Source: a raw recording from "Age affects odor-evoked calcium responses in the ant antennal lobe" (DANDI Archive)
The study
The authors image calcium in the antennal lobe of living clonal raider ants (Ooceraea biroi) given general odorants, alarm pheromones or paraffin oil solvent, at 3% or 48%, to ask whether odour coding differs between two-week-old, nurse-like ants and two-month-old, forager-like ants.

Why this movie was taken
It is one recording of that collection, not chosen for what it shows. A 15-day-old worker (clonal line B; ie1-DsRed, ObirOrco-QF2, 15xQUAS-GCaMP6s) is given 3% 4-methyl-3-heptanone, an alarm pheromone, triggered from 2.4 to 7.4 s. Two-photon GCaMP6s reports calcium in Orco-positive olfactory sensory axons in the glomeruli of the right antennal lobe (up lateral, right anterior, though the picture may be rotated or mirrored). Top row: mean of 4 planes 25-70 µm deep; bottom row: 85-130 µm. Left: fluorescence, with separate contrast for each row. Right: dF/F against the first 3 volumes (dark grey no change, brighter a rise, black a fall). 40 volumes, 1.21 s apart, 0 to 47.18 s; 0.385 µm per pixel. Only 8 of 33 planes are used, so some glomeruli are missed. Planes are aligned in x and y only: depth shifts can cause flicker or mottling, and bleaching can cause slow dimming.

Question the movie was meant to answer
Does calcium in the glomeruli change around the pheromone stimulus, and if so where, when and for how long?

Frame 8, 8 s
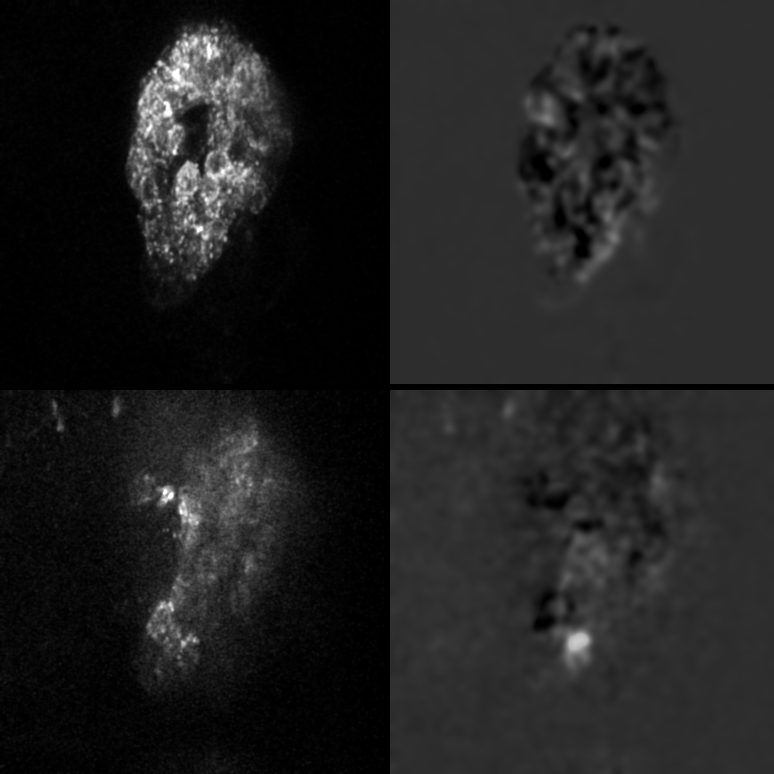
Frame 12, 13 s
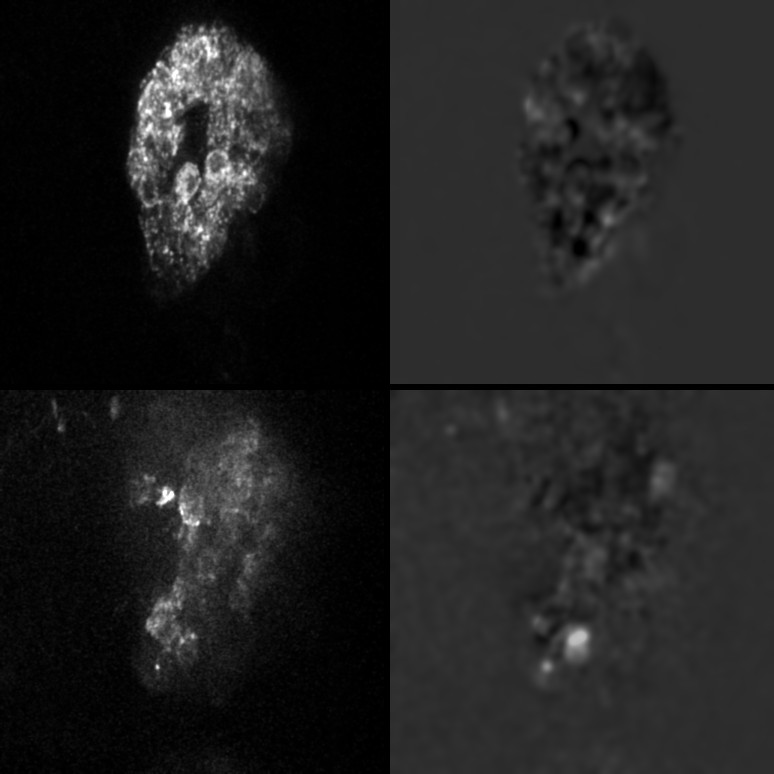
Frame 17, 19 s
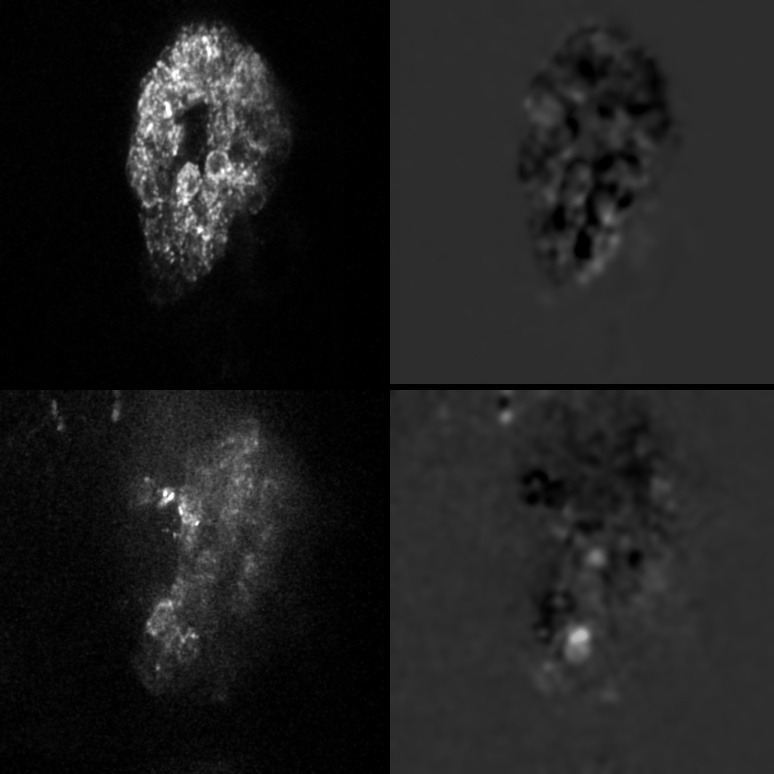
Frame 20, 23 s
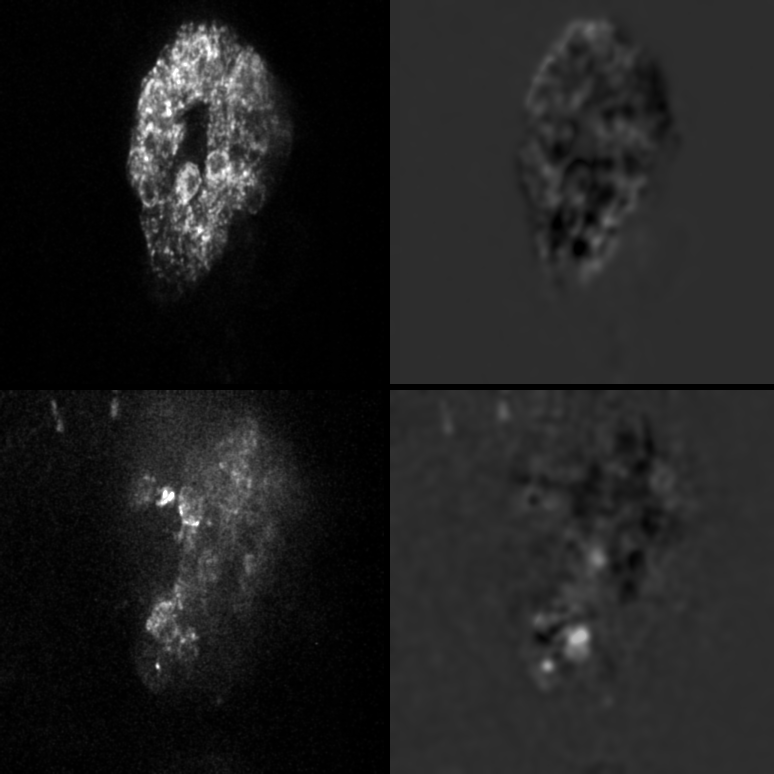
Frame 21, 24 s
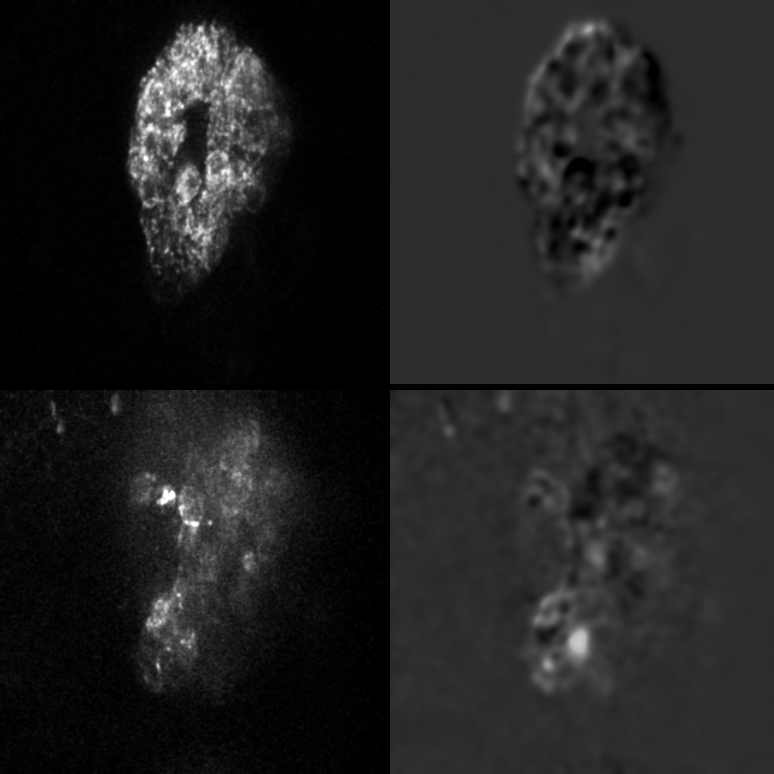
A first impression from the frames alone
One deep glomerulus-sized site stays active long after the pheromone pulse, then falls in about two volumes. Seen: the terminals become distinct by 6 s, hold roughly 60-85% above baseline from 8 to 24 s (about 17 s past the trigger end), drop to about 30% by 27 s, and linger weakly to about 41 s. Known: GCaMP6s usually decays within a few seconds, so a plateau this long is not sensor decay alone. A plateau followed by a rapid fall is unlike simple exponential clearance. Inference: continued receptor firing may switch off when residual odour drops below threshold, the receptors may adapt, or calcium may be extruded slowly. Part of the drop coincides with a depth shift at 24-27 s, so its steepness is uncertain. The earlier notes say the same ant's second pheromone trial was also prolonged, whereas two other young ants showed no such hotspot, so individual differences or sampling also need explaining.

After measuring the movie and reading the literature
Ant alarm-smell site stays lit after the puff
In one young ant, a single spot in the brain's smell centre stayed bright for roughly 10 to 18 seconds after a five-second puff of alarm pheromone in both of the two trials opened; the sudden drop at the end is clear in one trial only, happened as the brain shifted in depth, and was a step down and not a full switch-off.

A clonal raider ant should represent its alarm pheromone in only a few of some 500 glomeruli. In this ant one deep site stands out: terminals near the narrow end of the lobe brighten during the puff, reach about +165% by 8.5 s and stay above half of maximum until about 25 s, some 18 s after the trigger ended. No control disc among 400 comes close (+1.41 against at most +0.30), and the rise survives matching each volume to its most similar pre-stimulus volume.

Several measurements count against the reader's wording. The site dims by about a fifth before the fall, so it is not a flat plateau. It does not switch off: at matched depth it drops from +1.7 to +0.7 and is still +0.3 to +0.4 at the end. The fall overlaps a depth shift at 20.6-25.4 s. On the other side, the fall between frames 21 and 23 is larger than in any of 400 simultaneous control discs and is the only large normalised fall in the trace. I call it a possible step, at about even odds.

Persistence appears in 2 of 2 pheromone trials of this ant. In the second it lasts until 17-19 s, about 10-12 s past the trigger end, with a lobe-wide rise besides; the location match is probable, not certain. The steep step is clear in 1 of 2 trials: the second trial's steepest fall is within the control extremes and rebounds. Ethanol in this ant gives nothing at a comparable depth. Neither of two other young ants shows a comparable hotspot, but their planes could not be matched, so this says nothing firm about other ants. The solvent movie comes from another, old ant.

The cause is untested. No odour trace, spike recording, same-ant solvent trial or 33-plane registration is available. Lingering odour is my first choice, since the Methods mention no photoionisation check or suction. Intrinsic slow responses are a serious rival: in Drosophila, with verified sharp pulses, about a quarter of sensory-axon responses outlast the odour, and terminal calcium adapts little.

The source authors integrate to frame 40 and plot 48% time courses; figures were not available, so their curves may already show slow endings. Four-plane averaging and x-y-only alignment could have shaped the fall, but hardly the compact repeated rise. I conclude: a real, prolonged sensory response in one ant, of a kind already known in flies, with an abrupt decline that remains unproven.

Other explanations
1) Prolonged signal entirely from depth motion: ~0.04; against, it persists at every matched depth and exceeds all 400 controls. 2) Genuine rapid step (receptor threshold or odour cut-off): ~0.45; for, 21>23 is the only large fall in the normalised trace and controls do not share it; against, depth shift at 20.6-25.4 s, four-plane averaging, signal remains +0.7 afterwards, trial 2 rebounds. 3) Residual odour as the main cause of persistence: ~0.55; no PID, exhaust or suction in the Methods read; ethanol cannot test it since the site does not respond to ethanol. Shorter persistence in trial 2 fits variable residue but also adaptation; trial order unknown. 4) Intrinsic slow calcium or prolonged ORN firing: ~0.35; Drosophila ORN axons do this with PID-verified steep pulses. 5) GCaMP6s decay alone: ~0.03. 6) Baseline error: frame 3 overlaps trigger onset and the site is +0.23 there, so dF/F is if anything understated.

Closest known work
Nearest: PMC5960692 (opened, Drosophila): a median 27% of ORN-axon responses are 'prolonged', outlasting a 10 s odour, with PID-verified pulses and suction. Same kind of event; differs in species, odours, and most glomeruli reaching baseline within the 20 s recording. PMC11265976 (opened; source): same dataset and sparse alarm-responsive glomeruli; AUC over the whole trial and 48% time series, no kinetic claim in the text read. PMC6581506 (passages opened, Drosophila): ORN-terminal calcium is sustained and glomerulus-specific in speed; not about an afterglow in ants. PMC10334690, tried from memory as the earlier ant imaging paper, is not in the open collection. Supersustained fly and mosquito ORN firing: recalled only, searches did not find it. What is left as new: a measured 10-18 s persistence at 3% pheromone at one site in one young ant, and an unproven step-like decline.

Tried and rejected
Exponential versus sigmoid fits with a depth regressor do not settle the shape; the depth score is confounded with time (signal correlation 0.77 in the main movie, -0.96 in trial 2), so part of trial 2's decline may also be drift. Bleaching, duplicate frames and saturation rejected. Display-scale dF/F rejected for amplitude. Cross-ant registration failed. Overlapping control discs are not 400 independent sites. Could processing have made it? Averaging four planes 15 um apart, x-y-only alignment and 8 of 33 planes could sharpen or blunt the fall and hide the site in other ants; they are unlikely to make a compact, odour-specific rise that repeats. Fluorescence was recovered from an 8-bit display with gamma 0.8, so amplitudes are approximate.

